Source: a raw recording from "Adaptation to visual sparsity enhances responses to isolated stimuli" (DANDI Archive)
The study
The authors image genetically targeted motion-vision neurons in the optic lobe of living, head-fixed Drosophila by two-photon microscopy while the fly views light and dark patterns. They ask whether and how these neurons adapt to stimulus sparsity, that is, whether contrast changes are rare and isolated or dense. The optic lobe is built of repeating columns, neighbours serving neighbouring points of the visual field.

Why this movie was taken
It is one recording of many, not chosen for what it shows. Mi1 neurons (ON-pathway medulla cells) express GCaMP6f (brighter = more calcium) in a female 2-7 days old (R19F01 driver). Top: fluorescence, fixed contrast. Bottom: change from each pixel's clip median (grey none, white brighter, black dimmer). One plane; first minute (0 to 59.69 s) of 13 min; 195 frames, each averaging 4 raw frames at a stated 13 frames/s (the file also gives 3). Background subtracted, smoothed; large alignment jumps undone in 32 raw frames; no bleaching correction. Stimuli and their times are not recorded; scale unknown; the picture may be rotated or mirrored. Speckle is photon noise; paired black and white edges may be tissue motion; faint stripes may be stray stimulus light.

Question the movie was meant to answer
Does calcium in Mi1 neurons change during visual stimulation, and if so when, where and in which direction?

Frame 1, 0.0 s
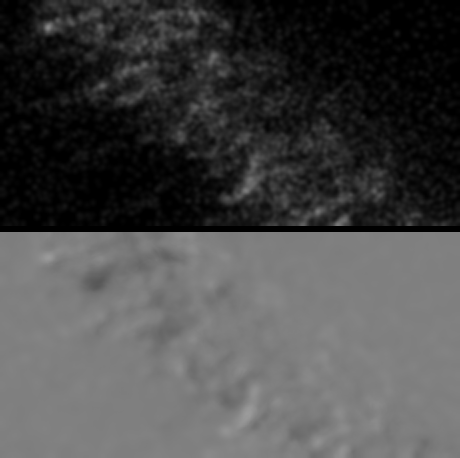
Mi1 neurons are being filmed in the medulla, where each visual column contains one. From other work, light makes photoreceptors inhibit the lamina neuron L1, so L1 releases less glutamate onto Mi1. Mi1 is then freed from inhibition and depolarizes, calcium enters, and Mi1 excites T4, the first direction-selective cells of the ON pathway. This sign change is not L1's alone: glutamate-gated and GABA-gated chloride channels both contribute to ON responses, across several synapses (PMC6845231). GCaMP6f reports the calcium, so a brightening patch should mean that a column's point in visual space has become lighter. The study asks whether such responses are rescaled when contrast changes are rare rather than dense.

At this moment the Mi1 population shows no coordinated response. Its neurites and arbors form a dim, patchy band across the plane, with a few brighter strands, including a curved process at the band's edge, that may reflect more indicator or a better-placed neurite as much as more calcium. Overall the band sits near its clip median, which is a midpoint rather than a resting level, so these cells may still hold calcium from earlier activity. The curved process and a spot near one end are slightly above it, while a few patches are below. Adjacent light and dark edges suggest the tissue sits slightly off its usual position.

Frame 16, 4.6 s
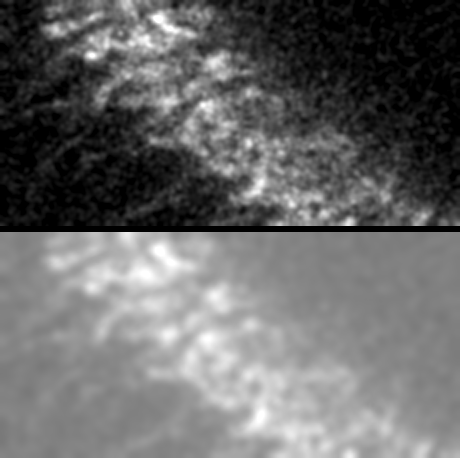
Mi1 neurons along the whole band gained calcium together, after a decline. From 0 to about 3.7 s their arbors lost more than half of their fluorescence, most of it in the first 1.2 s, and the curved process at the edge nearly vanished. Calcium left from earlier activity may have been clearing, although the arbors also sat slightly off their usual place, so slipping focus may contribute.

Between 4.0 and 4.6 s the arbors became about eight times brighter, well above the clip median, in every visible column, and all parts of the band were halfway up within about 0.1 s of each other. Such a synchronous rise fits a widespread light increment: L1 would reduce glutamate release, relieving the chloride-channel inhibition of many Mi1 cells at once. A small moving feature should instead recruit columns in sequence. However, thin processes beside the band also appeared and the background rose slightly, so refocusing or stray light may contribute. Its time course should help separate these explanations.

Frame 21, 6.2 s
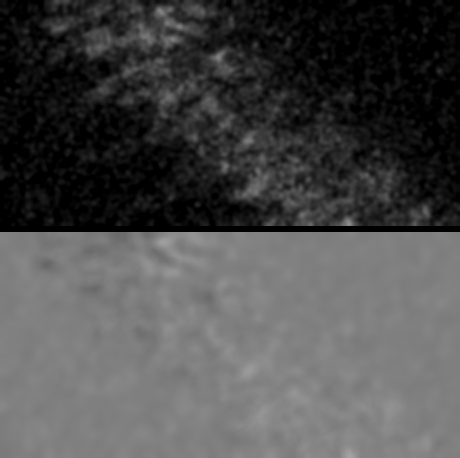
The Mi1 neurons have ended a shared calcium transient. Their arbors held near peak until about 4.9 s, eased slightly by 5.2 s, then dimmed together along the whole band, reaching roughly the clip median by 6.2 s. The brightest patches and the curved process mostly faded in place, and the thin processes beside the band faded too. This supports a real calcium rise and fall in Mi1 arbors and neurites, and weakens refocusing as the main cause.

The steepest fall, from 5.2 to 5.8 s, is compatible with GCaMP6f releasing calcium as channels close and cells pump it out. Two causes remain possible: light fell again, so L1 resumed glutamate release and inhibited Mi1, or the ON response decayed by itself under steady light. No columns clearly lagged, which again favours a widespread input over a small moving feature. The small light-dark pairs left at one end are probably slight tissue shifts.

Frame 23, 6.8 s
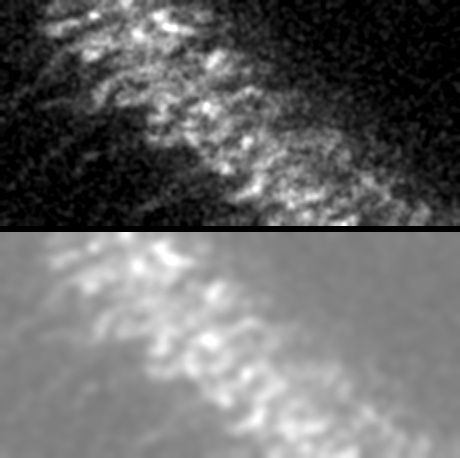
The Mi1 neurons have begun a second shared calcium rise, about two seconds after the first. Between 6.2 and 6.5 s their arbors brightened about 2.5-fold along the whole band, and most of the gain came within that one step. By 6.8 s they had risen further to nearly the first peak, with sharper strands that may partly reflect less tissue motion. This rise is faster than the roughly one-second fall before it, as expected if calcium enters quickly through opened channels but is cleared, and leaves GCaMP6f, more slowly.

The same thin processes beside the band lit up again, which suggests these are Mi1 neurites. The gain follows the shapes of arbors and processes; even stray light would instead lift all tissue alike, and was in any case largely subtracted with the background. A renewed response probably needs a new light increment, so light may well have fallen in between, releasing L1's glutamate again. The first response left the cells able to respond strongly, though any subtle adaptation cannot be judged without stimulus timing.

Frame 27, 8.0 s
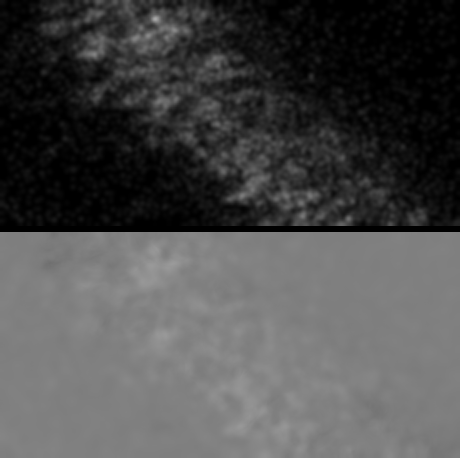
The Mi1 neurons are ending their second shared calcium transient, on nearly the same course as the first. Their arbors stayed near peak to 7.1 s, eased slightly by 7.4 s, then lost most of the gain by 8.0 s, while the thin processes beside the band faded from view. No stretch of columns clearly led or lagged, so the cells probably again lost a common drive.

The decline over 0.6 s is close to GCaMP6f's own decay, so calcium entry probably dropped sharply as Mi1 repolarized, with pumps clearing what remained. Two similar rises and falls, about two seconds apart, suggest a repeated widespread stimulus such as light and dark periods, with L1 glutamate inhibiting Mi1 when light falls; a self-limiting ON response or a rhythm within the brain is not excluded. The arbors remain visible and a few patches sit just above the clip median, so this is not necessarily full rest.

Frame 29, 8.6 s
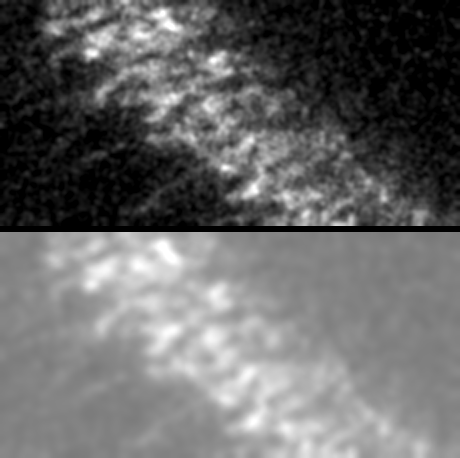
The Mi1 neurons have begun a third shared calcium rise, again about two seconds after the one before. Their arbors were modestly above the clip median by 8.3 s and several times brighter than at 8.0 s by 8.6 s, along the whole band. The intermediate step need not mean slow entry: each image averages about 0.3 s, so depolarization may have begun partway through it. No wave of activity crosses the columns, and the thin processes beside the band reappear clearly by 8.6 s while the empty tissue opposite stays dark.

Three rises at nearly even spacing strengthen the case for a regularly repeated, widespread light increment, each relieving L1's glutamatergic inhibition; an internal rhythm remains possible without stimulus times. The cells were re-excited before clearly settling to a floor, so calcium left from the second transient may add to this one. Patchy brightness within the band probably reflects arbor density and indicator level more than different visual input.

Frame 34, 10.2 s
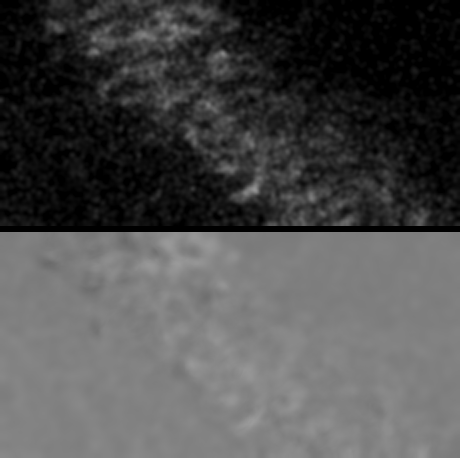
The Mi1 neurons have completed a third shared calcium transient. Their arbors brightened slightly further to a peak near 8.9 s, eased by 9.2 s, then lost most of the gain by 9.8 s and were close to the clip median by 10.2 s. The whole band again fell together with no clear sweep across columns, so a common drive probably weakened, whether light fell and L1 inhibition returned or the ON response ended by itself.

The thin processes beside the band were already faint at 9.2 s, before the arbors' steepest fall. Thin neurites can clear calcium faster because they have more membrane per volume, but their weak signal would also sink into noise sooner, and a small focus shift could hide them.

The third peak shows no obvious loss of strength, so strong adaptation over these repeats is not apparent. If the two-second rhythm holds, the cells should brighten again almost immediately.

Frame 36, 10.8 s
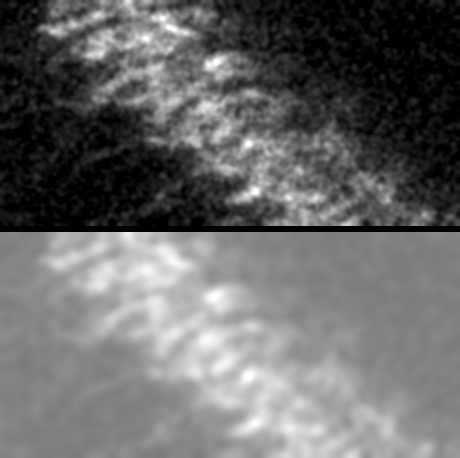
The Mi1 neurons have begun a fourth shared calcium rise, on the beat that a two-second rhythm predicted. Their arbors went from near the clip median at 10.2 s to more than twice as bright at 10.5 s along the whole band, then climbed to about the earlier peaks by 10.8 s. About two thirds of the gain therefore came within one 0.3 s step, as in the second rise, with no visible sweep across columns. Such regular timing favours a periodic, widespread light increment relieving L1's inhibition, although a rhythm within the brain could also keep time.

The thin processes beside the band lit up as well, but not identically: one straight process was clearest at 10.5 s and partly lost by 10.8 s, when a curved one farther along showed better, while the arbors stayed bright. Small tissue shifts probably move these neurites through the plane, so their early fading in the third transient is weak evidence for faster calcium clearance. The response remains strong, again without obvious adaptation.

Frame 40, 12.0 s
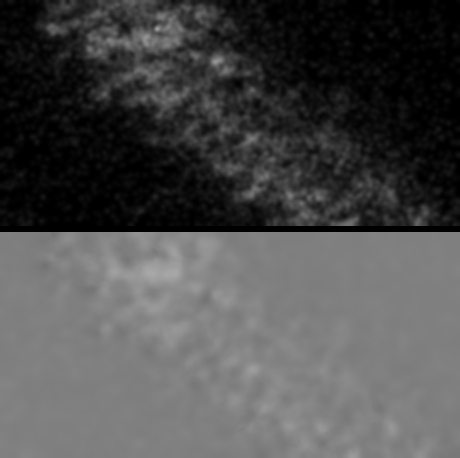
The Mi1 neurons are ending their fourth shared calcium transient. Their arbors held near peak until 11.1 s, eased by 11.4 s, dropped most visibly by 11.7 s, and by 12.0 s were only slightly above the clip median. The fall again began within about a second of the rise. That repeated timing fits light periods of roughly one second, with L1's inhibition returning at each dark step, but an ON response that ends by itself could look the same.

The arbors at one end of the band kept more signal at 12.0 s than those farther along, although both had been bright at 10.8 s. Those columns may clear calcium more slowly or lose their drive slightly later, but a small tissue shift could also produce this gradient. The thin processes were still faintly visible at 11.4 s and were lost as the arbors dimmed, so the neurites do not consistently empty of calcium first.

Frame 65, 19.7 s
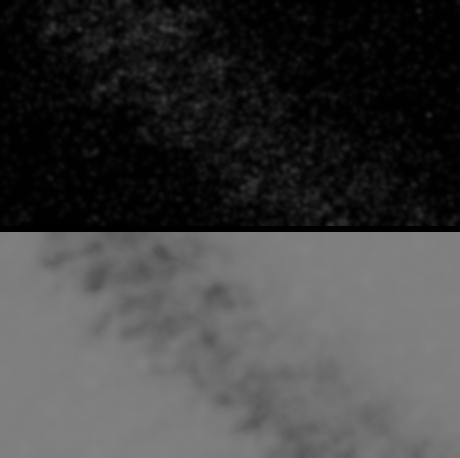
The Mi1 neurons gave three more shared pulses and then left the repeated excitation, settling to a lower calcium level. Their arbors peaked at about 12.9, 14.8 and 16.9 s, making seven pulses at a steady spacing of two seconds, and fell close to the clip median between them. By 18.5 s they were below the median along the whole band, and by 19.7 s darker than in any earlier trough. The beat due at about 18.9 s did not come.

The missing beat suggests the light increments stopped and steady inhibition returned. The final fall has a time constant of about 0.7 s, much like the falls between pulses, so each earlier trough near the median was a recovery cut short by the next rise.

The seventh peak was about 8% below the first, so adaptation over the train is slight at most. At 16.0 s, arbors at the same end as at 12.0 s again held more signal; they fell perhaps 0.1 s later than the rest, through slower decay or later drive.

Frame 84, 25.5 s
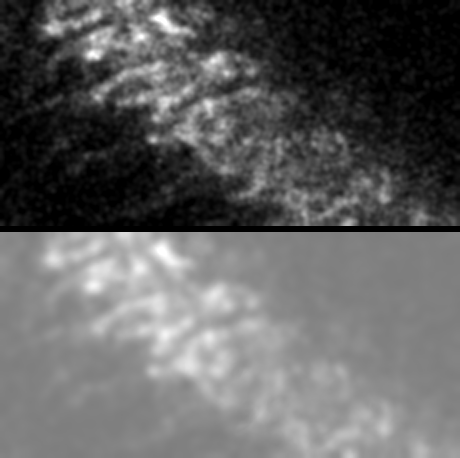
The Mi1 neurons rested for about five seconds and were then strongly excited again, more gradually than before. From 19.7 to 24.0 s their arbors stayed below the clip median along the whole band, dimming slightly further until about 21.5 s, as expected if pumps were clearing the last calcium from the pulses. No pulse interrupted this rest, so the two-second beat had stopped.

The arbors began to brighten at about 24.3 s and climbed over roughly a second, about twice as long as the rises in the pulse train. By 24.9 s both ends and the mid-band had reached or neared the median, while the columns around the curved process were still well below it. By 25.5 s every visible column was several times brighter, and the thin processes beside the band had reappeared. Scanning one image takes under 0.1 s, so line-by-line sampling cannot explain this spread; light probably reached different columns' points in visual space at slightly different times, or ramped up slowly.

A rhythm that pauses and resumes fits a stimulus schedule better than a free-running brain rhythm, though it does not exclude one.

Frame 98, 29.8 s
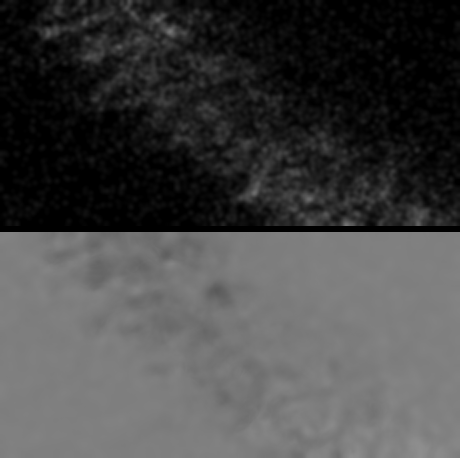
The Mi1 neurons held high calcium for about three seconds in two humps, then lost it in order along the band. Their arbors peaked at about 26.2 s, dipped at 26.8 to 27.4 s, peaked again near 28.0 s, and were below the clip median almost everywhere by 29.8 s. The dip was deep on the curved-process side, about a third of the signal, and slight at the opposite end. The thin processes beside the band persisted into 28.3 s and were lost in the fall.

Two humps about two seconds apart suggest renewed drive rather than one steady depolarization, with the drive weakening in some columns more than in others. In other recordings, Mi1's response to a 5 s light flash is a transient that settles to a plateau within 2 s (PMC6845231), so a fall to the floor more likely means that light dropped.

The end opposite the curved process fell first and the end beyond it fell last, with half the gain gone at about 28.7 and 29.4 s. The columns that dipped also recovered and fell late, so the response was not synchronous; a pattern moving across the visual field could do this.

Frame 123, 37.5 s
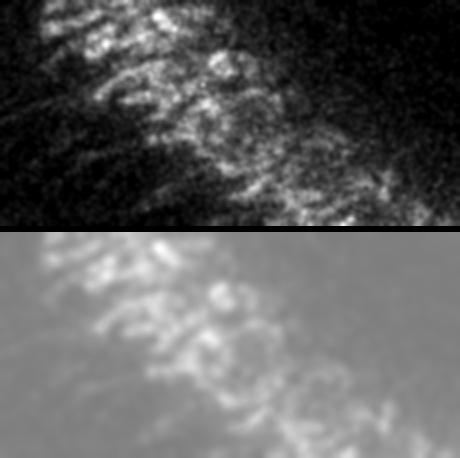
The Mi1 neurons rested for several seconds, then were strongly excited again. Their arbors sank below the clip median along the whole band by 31.1 s and were faintest around 32.0 to 34.2 s, as expected if inhibition kept calcium channels mostly closed while pumps cleared the remaining calcium. By 37.5 s every visible column was about ten times brighter than that floor, with the thin processes beside the band back in view.

The arbors crept up slightly at 34.5 to 35.7 s. This could be weak graded drive or easing inhibition, but the sharper strands also allow a small focus shift. The main rise then gathered pace from about 36 s. Both ends of the band passed the median by 36.6 to 36.9 s, whereas the columns around the curved process did so only by 37.2 s, about 0.3 s behind the end opposite them when half the gain was reached. The same columns were late in the previous rise, so this order may reflect where their points in visual space lie.

This uneven, gradual start argues against one sudden light step over the whole field. Strong recruitment after the rest again shows no obvious loss of responsiveness.

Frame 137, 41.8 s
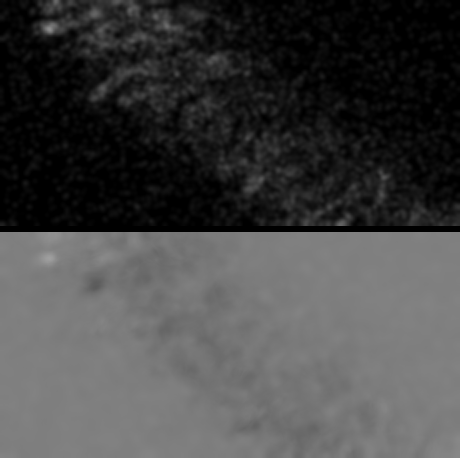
The Mi1 neurons gained more calcium, held it high, then lost it in sequence along the band. Every visible column brightened further to a peak near 38.2 s. By 39.7 s the arbors around and beyond the curved process had lost most of their gain, whereas those at the opposite end were still strongly bright and outlasted them through 40.3 s. Half of the gain was gone at about 39.6 s on the curved-process side but only at about 41 s at the opposite end, with the columns between falling in order.

Before the fall finished, the arbors on the curved-process side brightened again briefly, most strongly at the far end beyond that process, from 40.3 to 40.9 s, while the mid-band stayed dim. Nearly the whole band then sank below the clip median by 41.8 s.

This spread exceeds what scan timing or GCaMP6f decay explains, and slower clearance could not cause a second rise. Drive probably ended at different times in different columns, perhaps as a dark edge crossed the visual field, and briefly returned to some. The order is opposite to that of the fall near 29 s. The thin processes beside the late-falling arbors also lingered at 39.7 s, supporting prolonged local activity.

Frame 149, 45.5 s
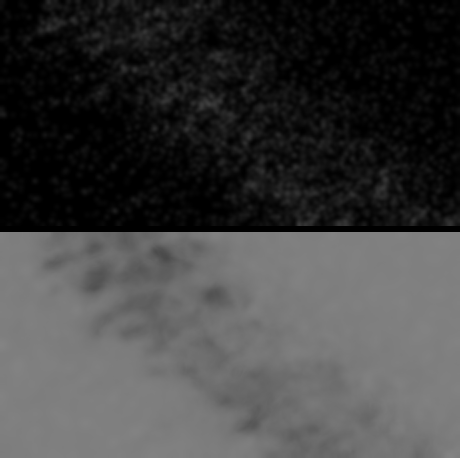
The Mi1 neurons kept losing calcium after the uneven response, rested for about two seconds, and may now be starting to gain it again. Their arbors dimmed along the whole band between 41.8 and 43.1 s, then stayed near a floor until 44.9 s. The spread between columns largely disappeared, as expected once inhibition holds them all and pumps clear the remaining calcium. The clip median therefore lies well above true rest.

By 45.5 s the arbors had brightened slightly all along the band, including around the curved process, though every part was still well below the median. This could be weak or beginning disinhibition. However, the signal is diffuse and the band's usual strands were almost unrecognizable from 43.1 to 45.2 s, more so than in earlier rests, so a focus shift may contribute both to this faint gain and to the depth of the dimming.

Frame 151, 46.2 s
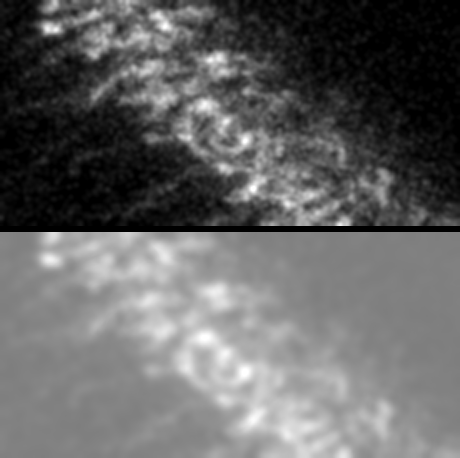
The Mi1 neurons have been strongly excited again after about two seconds of rest. Their arbors went from near the floor at 45.5 s to several times brighter by 45.8 s, and every visible column was well above the clip median by 46.2 s, with the thin processes beside the band back in view. Such fast entry, unlike the gradual start of the two previous responses, fits an abrupt, widespread light increment that relieves inhibition and lets Mi1 depolarize.

The rise was nearly even. At 45.8 s the mid-band and the columns around the curved process were clearly above the median, while parts of the opposite end had only reached it; these caught up by 46.2 s. The difference amounts to about 0.1 s, shorter than one image, so it gives at most weak evidence that drive reached the opposite end later. The strands also shifted and sharpened between images, so tissue motion may contribute. The faint glow at 45.5 s was probably the start of this response.

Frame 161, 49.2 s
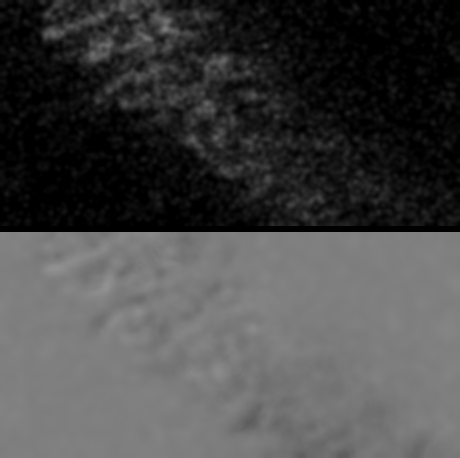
The Mi1 neurons gained more calcium, stayed highly active for about two seconds, then lost it in sequence along the band. Every visible column brightened to a peak near 47.1 s. By 47.7 s the arbors around and beyond the curved process had clearly dimmed while those at the opposite end stayed strongly bright, and at 48.6 s the former were below the clip median while the latter were still above it. By 49.2 s nearly all were at or below it.

Half of the gain was gone at about 47.9 s beyond the curved process and at about 48.5 s at the opposite end, with the columns between falling in order. This is the same direction as at about 40 s, with a shorter lag. The rise had been almost simultaneous, so the order comes mainly from the ending: a moving dark edge returning inhibition column by column could produce it, while slower clearance at the opposite end or focus tilt could contribute. The thin processes agree: those beside the curved process had mostly faded by 47.7 s, while one beside the opposite end lingered.

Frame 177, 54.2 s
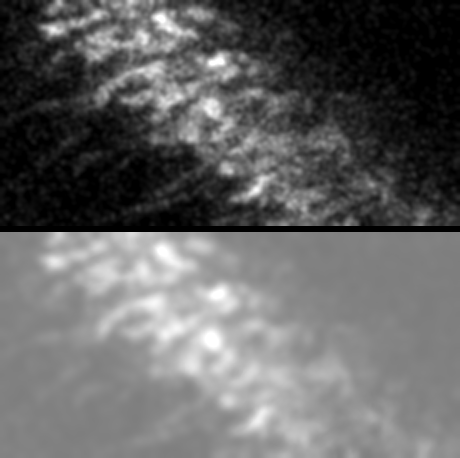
The Mi1 neurons emptied to their floor, rested for about two seconds, then were strongly re-excited, beginning mid-band. By 50.2 s the whole band lay below the clip median, and it stayed faint through 52.6 s with the column differences gone, as expected if inhibition held all columns while pumps cleared the remaining calcium.

At 53.2 s the mid-band arbors had already passed the median, while those around the curved process and at both ends had brightened from the floor but remained partly below it. By 54.2 s every visible column was several times brighter, with the end beyond the curved process the weakest. The thin processes follow suit: one leaving the band near its middle was visible at 53.2 s, and more had joined by 54.2 s.

A mid-band start spreading both ways, over about 0.3 s or more, does not fit a simple end-to-end sweep. Perhaps light reached the mid-band's points in visual space first, or its cells respond faster; line-by-line scanning alone should not favour the middle, though tissue bending through the plane could.

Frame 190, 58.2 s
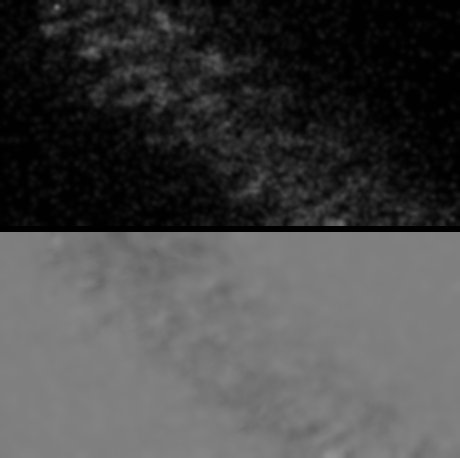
The Mi1 neurons held high calcium for almost three seconds, then lost it with only a small lag between columns. Every visible column stayed strongly bright from 54.2 to 56.9 s, with a shallow dip near 55.7 s and a second peak at about 56.5 s. The end beyond the curved process, weakest at 54.2 s, kept gaining until 56.6 s as the opposite end began to ease, so drive may have arrived later there. Such a plateau, well beyond GCaMP6f's decay time, needs continued calcium entry, through either steady disinhibition or closely repeated light increments.

About half of the gain was gone by 57.5 s, and by 58.2 s the whole band lay below the clip median. The thin processes were already lost at 57.5 s. The end opposite the curved process fell first and the end beyond it last, about 0.3 s apart, so inhibition probably returned to all columns within a short time.

The same columns fell well over a second apart, and in the opposite order, at around 40 s. A fixed difference in calcium clearance cannot explain both, so differing stimulus timing is more likely. The cells may still be clearing calcium.

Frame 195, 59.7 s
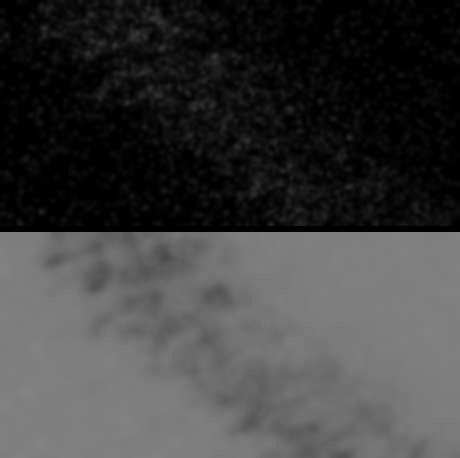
The Mi1 neurons finished clearing calcium and have settled near their low resting level along the whole band. Their arbors kept dimming from 58.2 to about 59.1 s, then changed little through 59.7 s. This last part is not a separate slow phase: it continues the drop before 58.2 s with about the same time constant, 0.7 to 0.8 s, as after the pulse train. Mi1 calcium therefore seems to fall along one course whenever excitation ends, set by clearance, the indicator and returning inhibition together. A focus shift is a weaker explanation, because the largest deficits sit in discrete patches at the arbors that had been brightest, while the tissue on either side is unchanged.

No column has begun another rise. Over this minute, Mi1 calcium signals repeatedly rose more than tenfold above this floor, at first as seven short pulses on a two-second beat, later as four longer responses in which columns led and lagged in changing order. Responses stayed strong, with at most slight decline within the train. The pauses and changing durations suggest visual drive, but without stimulus times sparsity effects cannot be tested.

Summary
Mi1 neurons pass light increments to T4 cells. In other work, light reduces L1's glutamate release, which helps disinhibit Mi1 so that calcium enters; GABA-gated inhibition also contributes to ON responses (PMC6845231). After a decline from 0 to about 3.7 s, Mi1 arbors along the whole band gained and lost calcium together in seven pulses at a steady 2.0 s spacing, peaking from 4.9 to 16.9 s. All columns rose within about 0.1 s of each other. Troughs stayed near the clip median because each next rise cut recovery short.

The cells then rested at a lower floor until about 24 s. Four longer responses followed, at about 25–29, 37–40, 46–48 and 53–57 s, each succeeded by rest, and calcium was back near the floor by 59.1–59.7 s. In these, columns rose or fell unevenly. Light periods that relieve inhibition, with dark periods restoring it, would explain this, but the light was not recorded. Responses stayed strong: the seventh pulse was about 8% below the first, and later peaks were higher.

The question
Yes for calcium change, when and where; the link to light is well supported but indirect. Mi1 calcium signals rise more than tenfold above the floor, then return, in every visible column and in the thin processes beside the band, as at 8.6 and 25.5 s; the low state is clear at 44.9 and 59.7 s. Dimming below the clip median is a return to that floor, not proof of active inhibition. Tissue shifts cannot easily explain repeated rises and falls largely in place.

First-minute recordings from two other flies follow nearly the same schedule, shifted by under a second: a train of two-second pulses ending near 17 s, a pause, then responses near 28, 39, 47 and 57 s. A rhythm private to one brain would not do this, so a shared stimulus is the likely cause. One of those flies had Tm2 (OFF) neurons labelled, and in the four long responses Tm2 brightened near the time Mi1 fell, which suggests that Mi1's falls mark light decrements. The recordings' clocks are not aligned exactly, so this is suggestive, not proof of ON selectivity, and sparsity adaptation cannot be tested here. Absolute durations assume 13 raw frames/s; at 3 they would be about four times longer, but the exact 2.0 s beat and decay of about 0.75 s favour 13.

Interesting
1. Columns did not always act together, and their order changed. Columns around the curved process lagged in the rises near 25 and 37 s. The side with that process fell first near 40 s, by over a second, and near 48 s by about 0.6 s, but its far end fell last near 29 and 57 s. The 53 s rise began mid-band. A fixed difference between cells cannot reverse order, so patterns moving in different directions across the visual field may explain this. Confidence: high for the lags, moderate for the cause. Test: map each column's receptive field and align its onset to stimulus records.

2. Responses changed from pulses about 1.1 s wide at half height to responses of about 2.3–3.9 s, and those near 26 and 55 s had two humps. Around 41 s one side brightened again mid-fall. Closely spaced increments may have partly fused, or Mi1 may sustain calcium entry under steady light. Confidence: high for the change, low for its mechanism. Test: present single light steps of varied length while imaging voltage and faster calcium indicators.

3. After the pulse train and after the last response calcium fell with about the same time constant, 0.7–0.8 s, and showed no separate slow tail. Clearance, the indicator and returning inhibition may each set this. Confidence: moderate, because focus may drift. Test: compare the fall with a faster indicator, and block Mi1's glutamate-gated and GABA-gated chloride channels.

